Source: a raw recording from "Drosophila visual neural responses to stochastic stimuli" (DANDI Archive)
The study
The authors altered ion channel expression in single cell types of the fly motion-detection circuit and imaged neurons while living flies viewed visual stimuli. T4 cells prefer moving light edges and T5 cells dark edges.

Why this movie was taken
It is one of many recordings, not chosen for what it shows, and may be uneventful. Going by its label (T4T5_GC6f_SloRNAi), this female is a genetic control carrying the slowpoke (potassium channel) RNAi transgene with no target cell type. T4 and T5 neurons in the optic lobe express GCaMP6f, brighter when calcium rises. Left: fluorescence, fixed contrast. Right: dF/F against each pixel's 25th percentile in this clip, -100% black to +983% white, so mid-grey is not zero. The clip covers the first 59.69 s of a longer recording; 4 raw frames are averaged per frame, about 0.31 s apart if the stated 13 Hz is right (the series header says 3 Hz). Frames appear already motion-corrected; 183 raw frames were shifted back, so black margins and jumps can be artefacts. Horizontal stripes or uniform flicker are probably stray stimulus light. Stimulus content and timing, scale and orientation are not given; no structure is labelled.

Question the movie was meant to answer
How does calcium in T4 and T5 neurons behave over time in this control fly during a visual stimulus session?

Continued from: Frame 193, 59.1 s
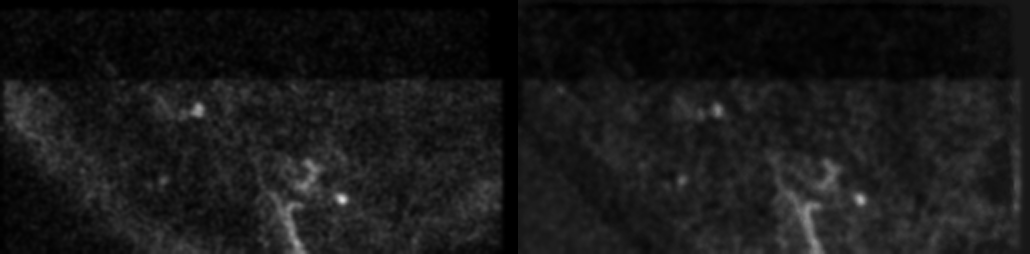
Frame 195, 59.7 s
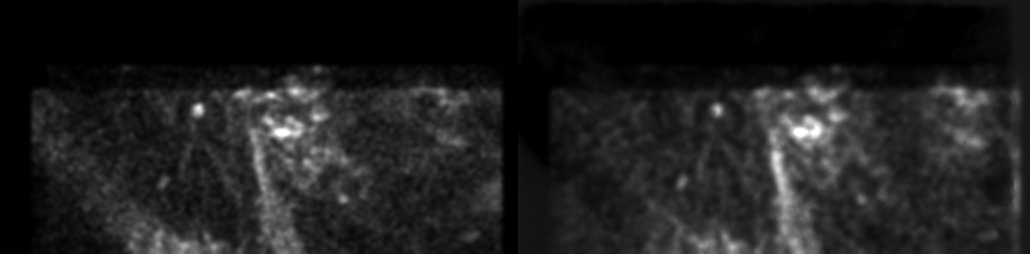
A fifth calcium wave is now sweeping through the T4/T5 population, so the activity at 59.1 s was probably a true onset rather than a focal change. By 59.4 s the lone neurite has become a bundle, which fits adjacent axons being recruited, and the curled process has become a mesh of bright beads, probably their terminals. By 59.7 s the beads first lit and the compact spot have faded, while those farther along are brightest, a separate cluster deeper in the neuropil appears, and the near stretch of band brightens. The bundle dims only slightly.

The order and the place match the start of the first wave: the same end of the bead field leads, activity moves the same way, and the beads lie near the same depth. The stray light is rising, as it was then. A bright edge moving in the first wave's direction would explain this, with T4 cells responding.

The reference spot holds its position and the blanked margin retreats only a little after 59.4 s, so displacement cannot explain this handover, though focus may contribute. The band lights after the beads, so its visible cells are probably not the ones that drove the first terminals. The clip ends mid-wave, leaving recovery unseen.

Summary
T4 and T5 neurons compare inputs from neighbouring visual columns. Motion in a cell's preferred direction depolarises it, and calcium enters and brightens GCaMP6f. The band is probably the T4 dendrite layer of the medulla, the neurites axons and the beads lobula plate terminals, although only some band-to-neurite links were visible.

After a brief initial decay, perhaps the tail of an earlier response, the population was at rest until one patch of band became active at 7.7–10.8 s. Five waves followed: 11.1–15.1, 22.8–25.8, 32.9–36.0 (with late neurites at 36.6–39.7), 45.8–48.9 s, and from 59.1 s to the end. Between them the cells returned close to baseline for several seconds, consistent with input ending and calcium being cleared.

Background light, which also changed where there was no tissue, rose at about 8.5–13 s, 33–37 s and from 57 s, and fell at about 20.5–26 and 45–50 s. It is probably stray screen light, and every wave fell within one of these changes. The band was strong in the first and third waves, during rising light, and several times weaker in the second and fourth, during falling light. Activity ran one way in the first, second and fifth waves and the opposite way in the third and fourth.

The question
The movie answers it largely. In this control fly, T4/T5 calcium is low at rest and rises in brief, ordered waves, starting roughly 10–13 s apart from 11 s onward. Individual processes are active for about a second or less in many cases, while whole episodes last several seconds. Frames at 6.8 and 30.5 s show rest; 11.7, 23.7, 34.2, 46.8 and 59.7 s show different active groups. Between waves, steady bright or dark screens left the cells quiet. The likeliest stimulus is a bright edge, then a dark edge, in one direction, followed by a pair in the opposite direction, with T4 dominating the bright-edge waves and T5 the dark-edge ones. Four other control recordings show the same light schedule; in the three where it was measured, the direction of activity reversed at the same times, so visual drive is far likelier than spontaneous activity. Exact stimulus content, and the T4 or T5 identity of any one process, remain inferred. Saturation, blanked margins and a change of imaging plane at about 37.5 s hide some onsets and peaks, and one control cannot show what slowpoke does.

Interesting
1. Waves running in opposite directions lit beads at different depths: the first two nearer the axons, the third and fourth deeper. T4 and T5 terminals are sorted into four lobula plate layers by preferred direction (PMC5582866), so these may be oppositely tuned layers. I am confident of the difference in depth and fairly confident of the cause. Layer-specific drivers with single-direction edges would test it.

2. Two families of axons crossed at an angle. One joined the band and was lit mainly during rising light; the other ran roughly parallel to the band and was lit mainly during falling light. They may be T4 and T5 axons, arriving from medulla and lobula. Confidence is high for the two families and moderate for the identities. T4-only and T5-only labelling would settle it.

3. Neurites stayed bright after their neighbouring stretch of band dimmed (12.9 and 34.8 s). Calcium may clear more slowly in axons than in dendrites, or later-excited cells may contribute. Confidence is moderate for the timing and low for the cause. Sparse labelling of single cells, with slowpoke knockdown in T4/T5, would test it.

The large frame shifts around episodes need not be fly movement. Many lost a strip of nearly the same width while landmarks stayed in place, so alignment jumps are a likelier cause; a calcium-insensitive marker would tell.

